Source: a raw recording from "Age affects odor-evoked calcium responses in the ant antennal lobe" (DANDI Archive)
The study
The authors image odour-evoked calcium in the antennal lobe of living clonal raider ants (Ooceraea biroi), about two weeks old (nurse-like) or two months old (forager-like), to ask whether odour coding differs with age. Ants receive five general odorants, two alarm pheromones or paraffin oil solvent.

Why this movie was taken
It is one of many recordings in that collection, not chosen for what it shows. A 60-day-old clonal line B worker gets 48% ethylpyrazine, a general odorant, triggered from 2.4 to 7.4 s. GCaMP6s (brighter when calcium rises) is in Orco-positive olfactory sensory axons in the glomeruli of the right antennal lobe. Two-photon imaging; 40 volumes, 1.21 s apart, 0 to 47.18 s. Top row: mean of 4 planes, 25-70 µm deep; bottom: 4 planes, 85-130 µm. Left: fluorescence; right: change from the mean of the first 3 volumes (dark grey none, brighter a rise, black a fall). Up is lateral, right anterior, though the picture may be rotated or mirrored. Pixels are 0.385 µm. Glomeruli outside these 8 of 33 planes are missed. Planes are aligned in x and y only; depth shifts can cause flicker or mottling, and bleaching slow dimming; neither is corrected.

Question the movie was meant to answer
Does calcium in the antennal lobe change around the ethylpyrazine stimulus in this older ant, and if so where, when and for how long?

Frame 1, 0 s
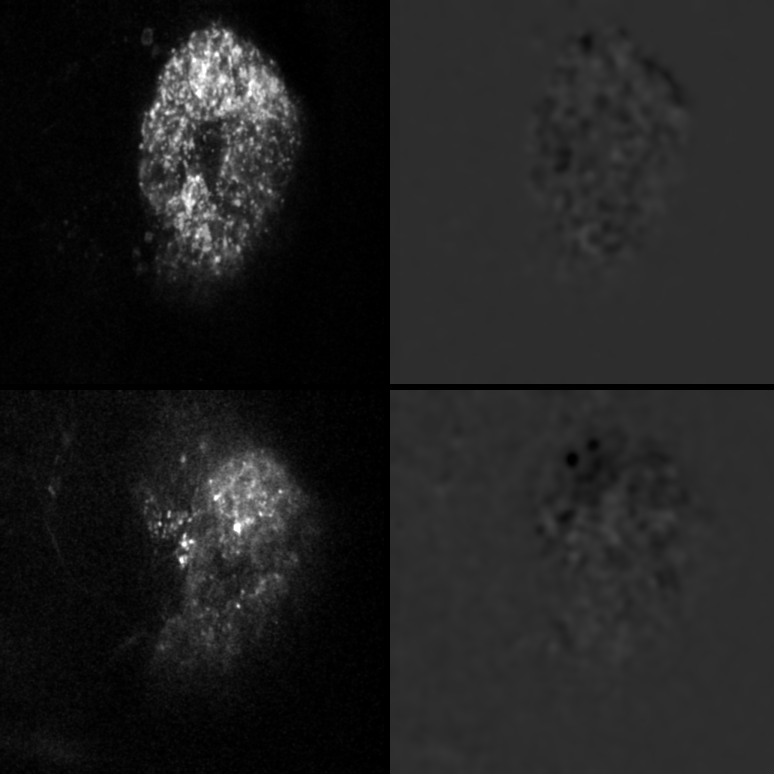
The olfactory sensory neurons of this ant send axons from the antenna into the antennal lobe, where axons carrying the same odorant receptor are known to converge on shared glomeruli, about 500 in this species. There they synapse onto projection neurons and local interneurons. Odorant binding opens receptor-Orco channels, the neuron fires, and calcium enters its terminals. GCaMP6s therefore reports the input to the lobe rather than the output. Ethylpyrazine is about to test which glomeruli this old, forager-aged worker recruits, and for how long.

At 0 s, before the odour, the lobe is at rest. Resting GCaMP fills the superficial neuropil as a dense, punctate ring of axon terminals around a poorly labelled core, probably neurites of unlabelled neurons. The deeper planes are dimmer, with one brighter domain and a cluster of intense puncta beside the neuropil, perhaps axon bundles entering it. Individual glomeruli are hard to outline.

The change maps show only fine mottling and no glomerulus-sized rise. Two small dark foci in the deep lobe are dimmer now than their three-volume average, so they must brighten within the next two volumes; spontaneous activity or a depth shift could explain them. The third baseline volume falls at odour onset, so a very fast response could slightly contaminate the reference.

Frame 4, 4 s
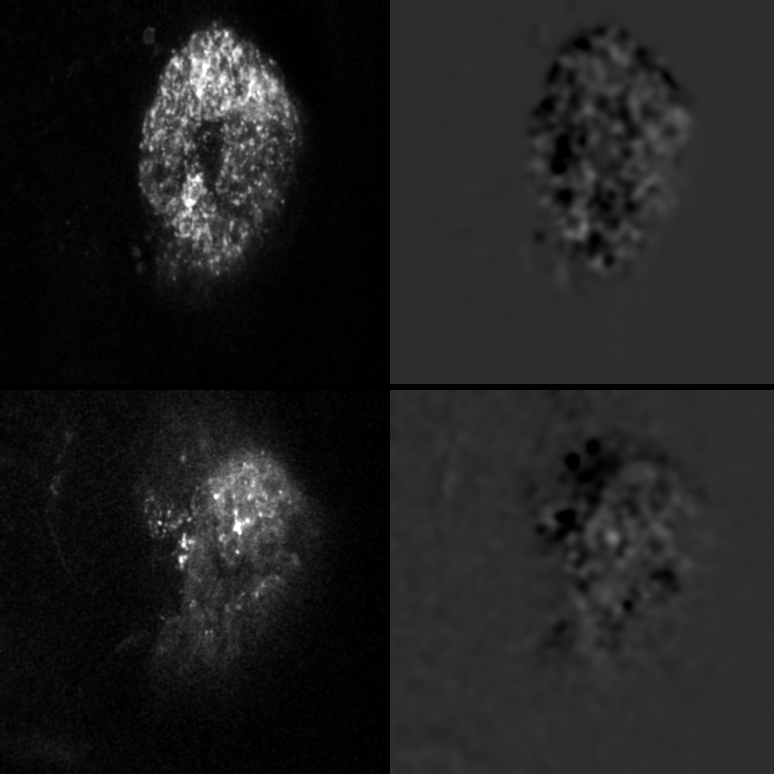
About 1.2 s after the ethylpyrazine trigger, the sensory axons show no clear glomerular calcium response. If one odour-tuned set of terminals had fired, its shared glomerulus should brighten as a compact patch. Instead, fine rises and falls sit side by side throughout both depths, stronger than in the three baseline volumes. This is what punctate axon terminals would produce if the brain shifted slightly in depth, moving some out of the imaged planes and others in.

The two small foci beside the deep bright domain support that reading: they were dim at 0 s, brightened at 1 s and are dim again now, together with neighbouring puncta. Displacement therefore now looks likelier than the spontaneous activity I considered earlier, and odour-driven inhibition is a weak explanation for a dip already present before the stimulus.

Faint rises at the anterior margin of the superficial lobe and within the deep bright domain could be early, weak input, but they barely exceed the mottling. Odour travel to the antenna and GCaMP6s's gradual rise may also delay a response, so the next volumes matter.

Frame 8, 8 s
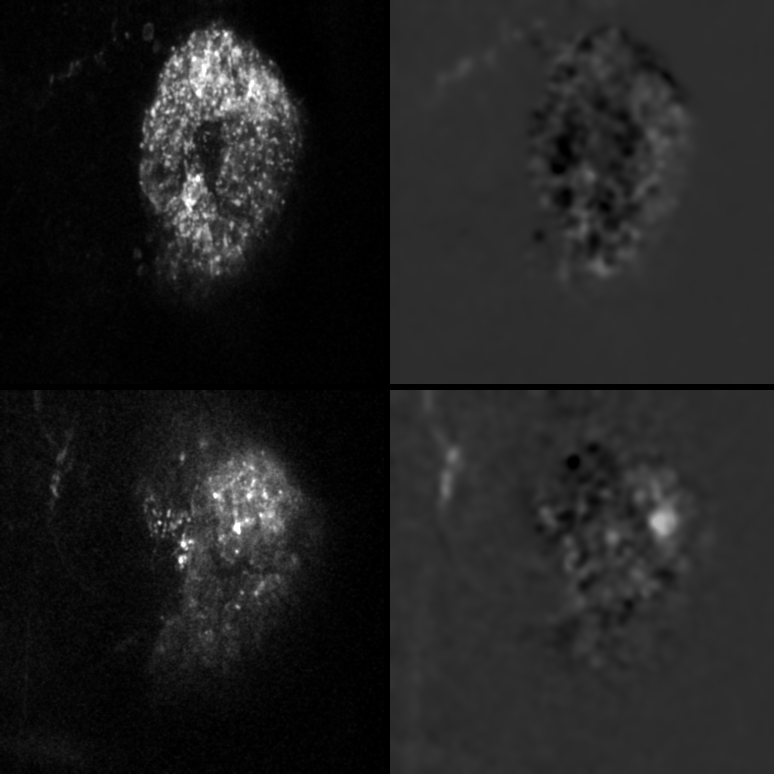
The sensory axons now appear to answer ethylpyrazine in one small part of the deep lobe. A compact patch at the anterior side of the bright domain stands out at 7 s and strengthens by 8 s, just after the trigger ends, with a weaker rise lateral to it. A growing, glomerulus-sized rise fits convergent terminals of one receptor type filling with calcium better than the scattered mottling of displacement does. The 4 to 5 s delay exceeds GCaMP6s's own rise time, so late odour arrival or slow receptor recruitment probably contributes. Two other old ants given the same odour show a delayed patch in the corresponding place and one given solvent does not, so a chance spontaneous event is unlikely.

The superficial anterior margin directly above it also rises faintly, perhaps through weak input or out-of-focus light. The rest of the lobe stays mottled, suggesting sparse recruitment.

Thread-like processes outside the lobe respond earlier, at both depths. They were already visible before the odour and brighten in place from 5 s, one volume after the brain's main shift, to roughly three times their resting fluorescence by 7 s. This looks more like calcium rising in labelled neurites than new tissue entering the planes, but they are unidentified, so I do not count them as glomerular input.

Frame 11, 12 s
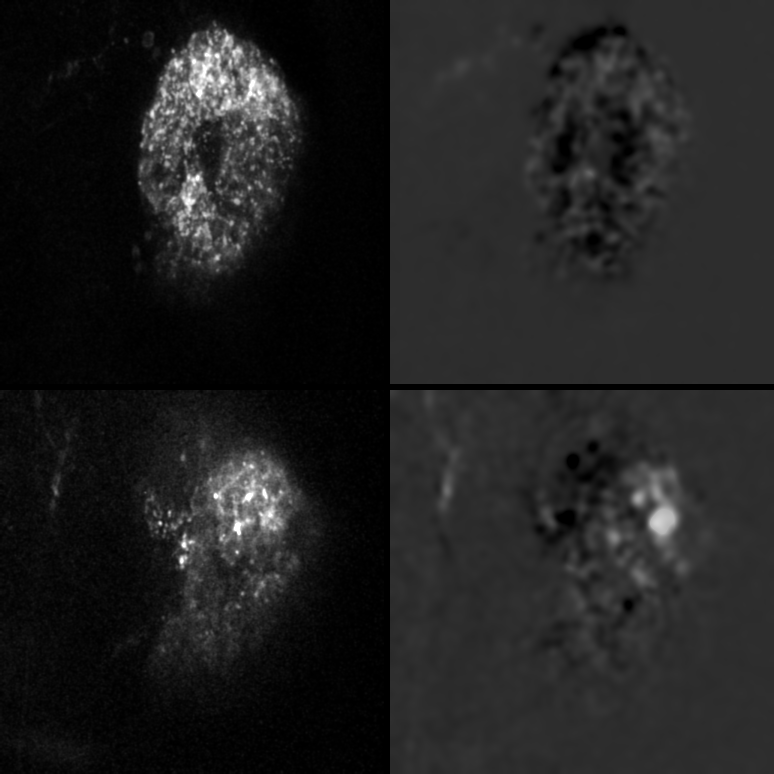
The sensory axons at the anterior side of the deep bright domain keep strengthening their response to ethylpyrazine, although the trigger ended at 7.4 s. Their patch stays in place and brightens through 12 s. GCaMP6s's slow decay could hold a signal up, but a continued rise implies that calcium is still entering, probably because odour lingers in the airflow or on the antenna and keeps the neurons firing.

The weaker lateral rise has become clearer, with a small separate focus beside the patch, so terminals of a second receptor type may be joining in; without glomerular outlines this is uncertain.

Displacement alone explains the patch poorly: at 10 s the superficial mottling eased while the patch stayed bright. The dark foci nearby, however, show that displacement has not gone away. The faint superficial rise has broken into mottling instead of growing with the patch, so weak input there now looks less likely.

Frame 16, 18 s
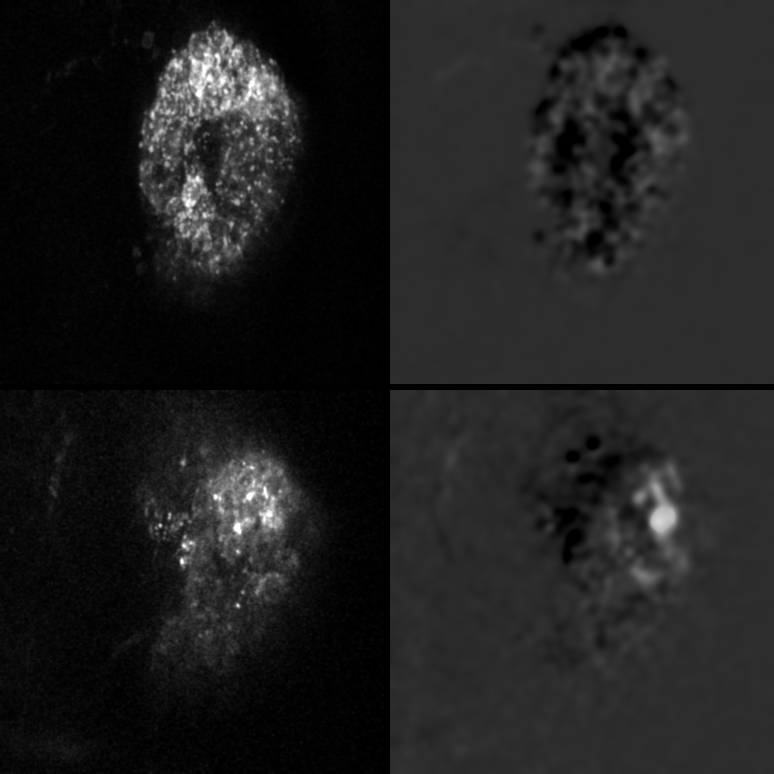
The sensory axons at the anterior side of the deep bright domain have stopped gaining calcium signal but are holding it: their patch stays in place at nearly constant strength from 12 to 18 s, at about twice its resting fluorescence or more, almost 11 s after the trigger ended. GCaMP6s normally decays within a few seconds, so a plateau this long suggests that calcium entry still balances clearance, perhaps because residual ethylpyrazine keeps the receptors open and the neurons adapt little. In Drosophila, too, some Orco-positive axons keep calcium raised after an odour ends (PMC5960692).

The lateral rise also persists and now almost joins the patch, while a weaker medial rise becomes more distinct from about 15 s. These may be terminals of other receptor types, but shifted puncta could contribute.

A lasting depth shift could also mimic a plateau. However, the thread-like processes outside the lobe have faded almost to rest by 18 s and the dark foci on the posterior side spread, while the patch hardly changes, so it does not simply follow displacement. The superficial lobe remains mottled, with no sustained glomerular response.

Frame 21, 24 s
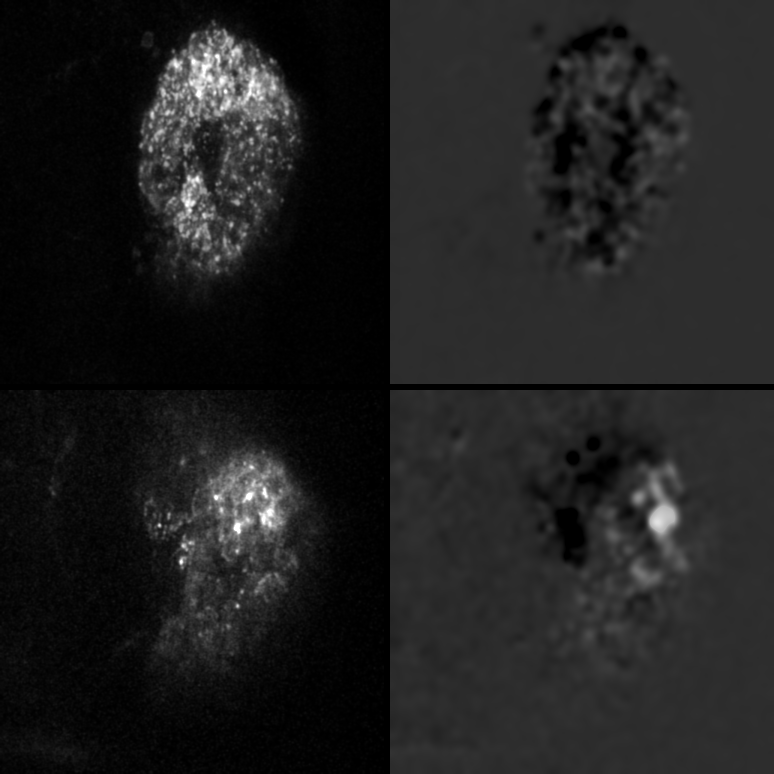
The sensory axons at the anterior side of the deep bright domain reach their strongest signal between 19 and 24 s, slightly above the 12 to 18 s plateau and more than double their resting fluorescence, nearly 17 s after the trigger ended. The lateral and weaker medial rises persist beside them. If this is ethylpyrazine input, calcium must still be entering at least as fast as it is cleared, perhaps because odour lingers and the receptors stay active. The thread-like processes are back at rest, so the two signals follow different courses even if the same odour started both.

Movement still has to be weighed. The punctate bundles on the posterior side stay below baseline, and their separate dark foci have largely merged, so the brain has not returned to its starting depth and some terminals may have come into better focus anteriorly. But in another ant given solvent alone, a displacement made deep puncta jump within one volume, whereas this patch took several volumes to build. In two other recordings from this ant, at slightly different depths, no comparably bright spot lies here at rest. A response therefore remains the better reading, with displacement possibly adding to its size.

The superficial lobe only flickers, without a sustained glomerular rise.

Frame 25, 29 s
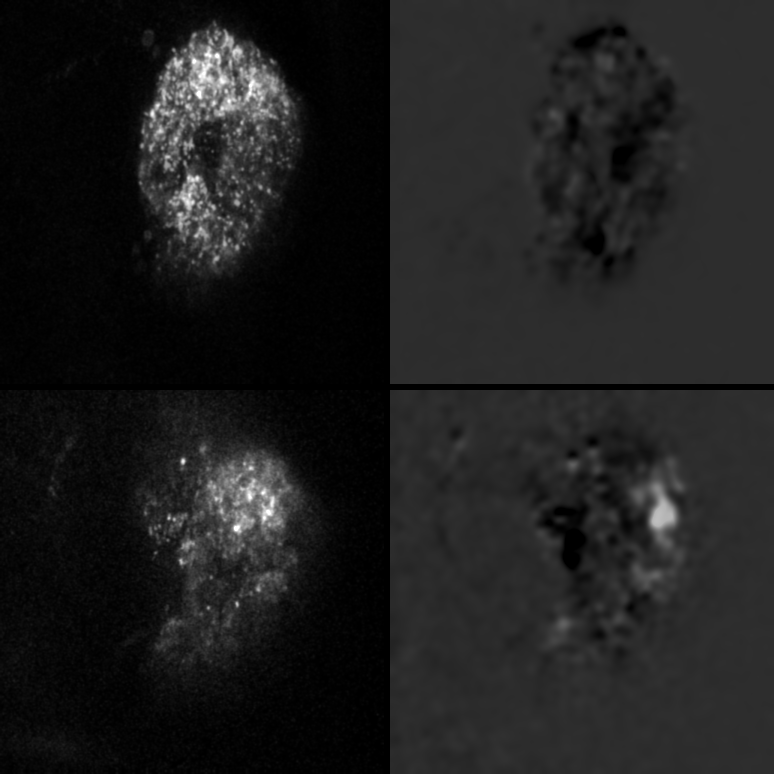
The sensory axons at the anterior side of the deep bright domain are beginning to lose calcium signal: between 24 and 28 s their rise over baseline falls by about a quarter, while the lateral puncta stay dark and the posterior bundles keep the same depressed level. This first decline, some 17 to 20 s after the trigger ended, suggests that calcium clearance now outpaces entry.

At 29 s the patch dips further, to a little over half its peak, but this step coincides with movement. Lateral puncta on the posterior side of the deep lobe reappear where there had been dark foci, so the brain probably moved partway back toward its baseline depth. The patch keeps its place through this shift, so displacement alone does not create it, though the posterior bundles remain partly dark and the return is incomplete.

The medial rise has also weakened, already by 28 s, while the lateral one changes less. Both could be input through other receptor types, but neither has a clear glomerular outline. A faint new medial rise on the posterior side appears at 29 s together with the puncta and is probably displaced tissue.

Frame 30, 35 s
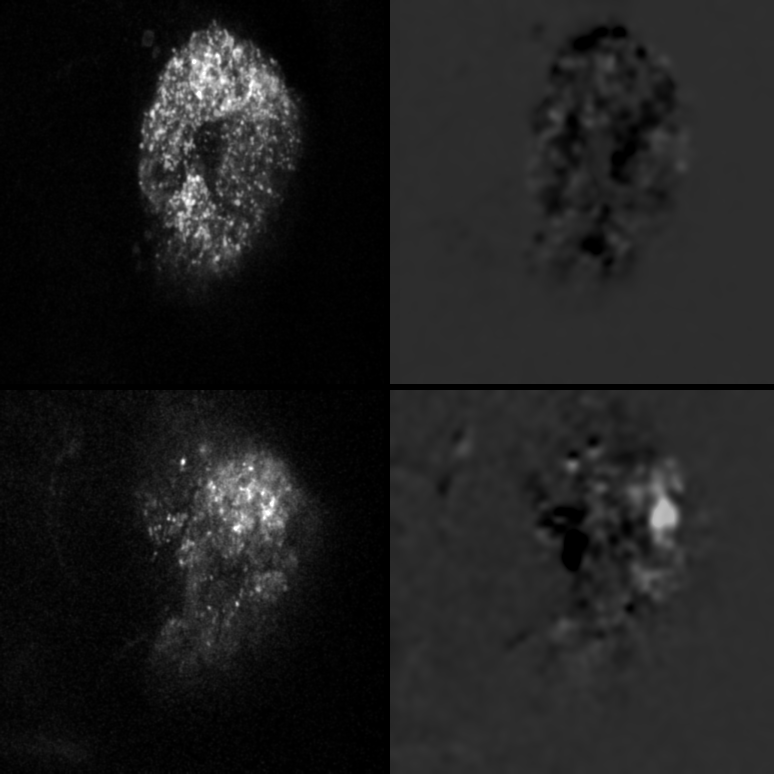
The sensory axons at the anterior side of the deep bright domain keep a raised calcium signal that is now below its peak. After the dip at 29 s their patch recovers at 30 s to about three quarters of the peak rise, holds at roughly that level to 34 s, then dips again at 35 s, almost 28 s after the trigger ended. Even when the lateral puncta are as dark as they were at the peak, the patch is weaker than it was then, so a slow fall in calcium probably underlies the brief dips.

The brain, meanwhile, moves back and forth. The partial return toward baseline depth at 29 s lasted one volume: by 30 s the posterior bundles had darkened and merged again, and at 35 s they partly separate as the lateral puncta reappear. The patch loses brightness in both of these volumes without leaving its place, so movement modulates its strength but does not create it.

The lateral rise holds almost steady through these shifts, while the medial one stays weak. The posterior medial rise faded at 30 s, supporting displaced tissue. The superficial lobe shows mottling on a slow lobe-wide dimming of nearly a tenth, which fits bleaching or drift.

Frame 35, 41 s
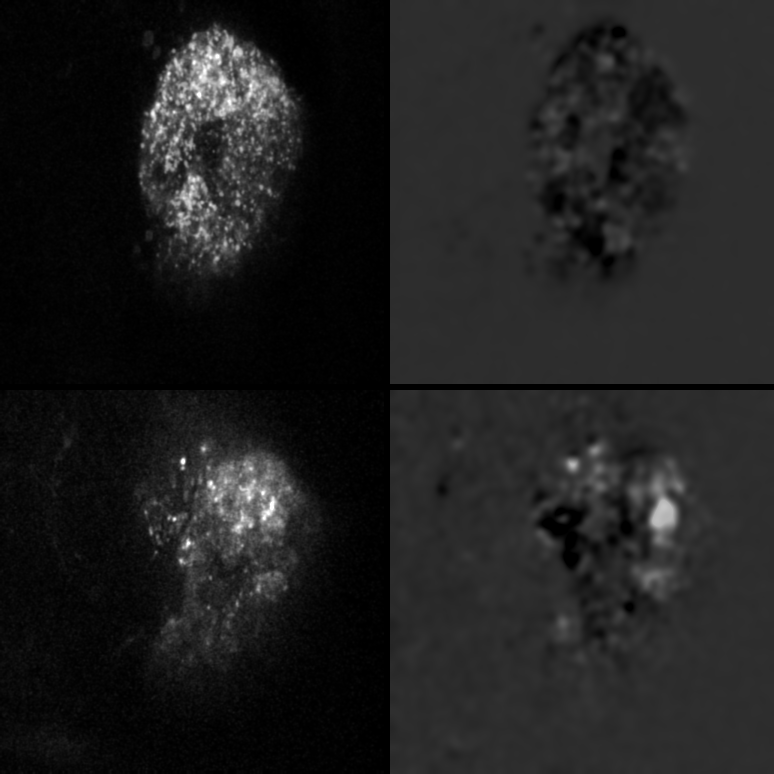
The sensory axons at the anterior side of the deep bright domain still hold calcium above rest at 41 s, nearly 34 s after the trigger ended, but at only a little over half their peak rise. Within 36 to 41 s the patch fluctuates around that level in the same place, so the decline is slow and incomplete. Decay of GCaMP6s alone would be faster, which suggests that calcium is still entering or being cleared slowly, for instance because some odour lingers; displacement may hold part of the signal up.

The brain is still jogging in depth. Lateral puncta brighten at 38 s, fall back at 39 to 40 s and brighten again at 41 s, when the posterior bundles partly reappear. The posterior medial rise returns then too, as it did at 29 s, which strengthens my view that it is displaced tissue. The medial rise beside the patch outlasts these jogs but sharpens with the last one, so its origin is unclear.

The superficial axons show more falls than rises. Bleaching or defocus probably explains this better than inhibition, and bleaching cannot produce the deep patch.

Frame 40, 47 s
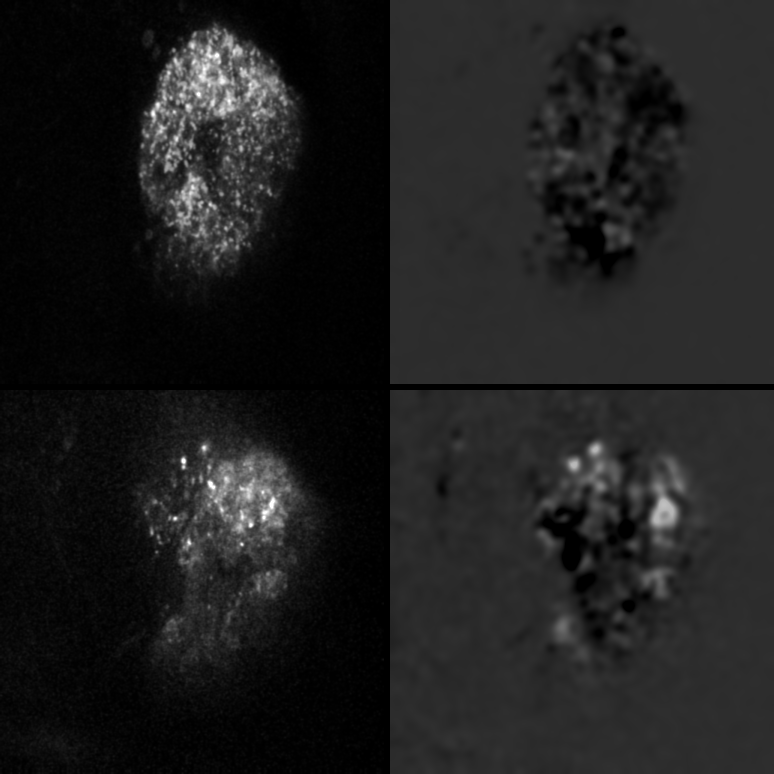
The sensory axons at the anterior side of the deep bright domain end the recording partly recovered: at 47 s, about 40 s after the trigger ended, their rise over baseline has fallen to roughly half its peak. The last part of this fall is gradual from 42 to 47 s, through volumes in which lateral puncta beside the posterior bundles are bright and volumes in which they are weak. Slow calcium clearance, or fading input, therefore explains it better than depth movement alone.

The lateral rise has thinned into streaks and the medial one is weaker after 44 s, so neither convincingly marks another receptor type here. Superficial fluorescence has dimmed by about a tenth overall, probably through drift and bleaching.

This older ant thus shows one well-supported candidate ethylpyrazine input: it rises from 7 to 8 s, peaks at about 19 to 24 s, then declines slowly from about 25 s without reaching baseline. Its gradual onset, fixed place and slow decline fit a prolonged sensory response. Displacement distorts its size, and its full duration exceeds the recording.

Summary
In this ant's antennal lobe, sensory axons are known to be grouped by odorant receptor into shared glomeruli. When odour opens receptor-Orco channels, the neurons fire and calcium enters their terminals, so GCaMP6s reports the lobe's input, not its output. At 0 s the terminals were at rest, forming a dense superficial neuropil around a poorly labelled core and a dimmer deep lobe with one brighter domain.

Ethylpyrazine was triggered from 2.4 to 7.4 s. The brain shifted in depth at 4 s, but no glomerulus-sized rise was clear. From 7 to 8 s, terminals at the anterior side of the deep bright domain brightened as one compact patch. It strengthened to a plateau at 12 s, peaked at about 19 to 24 s at more than twice its resting fluorescence, then declined slowly to about half its peak rise by 47 s. Weaker lateral and medial rises joined it. The superficial axons showed only mottling and a slow dimming of about a tenth, probably from drift and bleaching. Depth movement also darkened the posterior bundles and exposed new puncta, so not every change was calcium.

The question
Yes, calcium probably changes, in one small place. The candidate response lies at the anterior side of the deep bright domain. It is absent at 0 and 4 s, appears at 7 to 8 s, peaks at 19 to 24 s, begins to fall at 25 to 28 s and is still raised at 47 s.

Comparison recordings favour odour-driven input over displacement. Two other old ants given ethylpyrazine show a delayed, long-lasting patch at the corresponding place. Another ant given solvent shows none there, and the alarm pheromone 4-methyl-3-heptanol gives this ant only a slight change. A second ethylpyrazine recording from this ant gives a much weaker rise near the same place, from about 10 s, so response strength varies or the glomerulus was partly missed. Movement dips the patch briefly, as at 29 and 35 s, and may add to its size. No sustained superficial response appeared, though unsampled glomeruli could have responded. These recordings cannot show an effect of age.

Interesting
1. The candidate terminals stay raised for about 40 s after the trigger, falling only to half. Lingering odour, weak adaptation or slow calcium clearance could sustain this; in Drosophila some Orco-positive axons also respond beyond odour offset (PMC5960692). My confidence in a real prolonged response is moderate to high, but low for its mechanism. Longer recordings, an odour sensor at the antenna and a calcium-insensitive reference fluorophore would separate these.

2. Thread-like processes posterior to the lobe, already visible at rest, brighten in place from 5 s and fade by about 20 s. The same early transient recurs in this ant's other ethylpyrazine recording and in one other ant given the odour, but is not evident with solvent or the alarm pheromone. They could be labelled neurites whose calcium rises before the glomerular patch, or tissue moved by a stereotyped reaction to the odour. I favour calcium, with moderate confidence. Tracing them in a fine depth stack and adding a reference fluorophore would test this.

3. The brain shifts one volume after the trigger and repeatedly afterwards. A step at the same moment occurs in the solvent recording from another ant, so odour is not required; airflow or a startle movement of antennal or feeding muscles could cause it. Confidence is low, because three baseline volumes cannot establish normal movement. Filming the ant during longer baselines, with and without airflow, would show what triggers it.

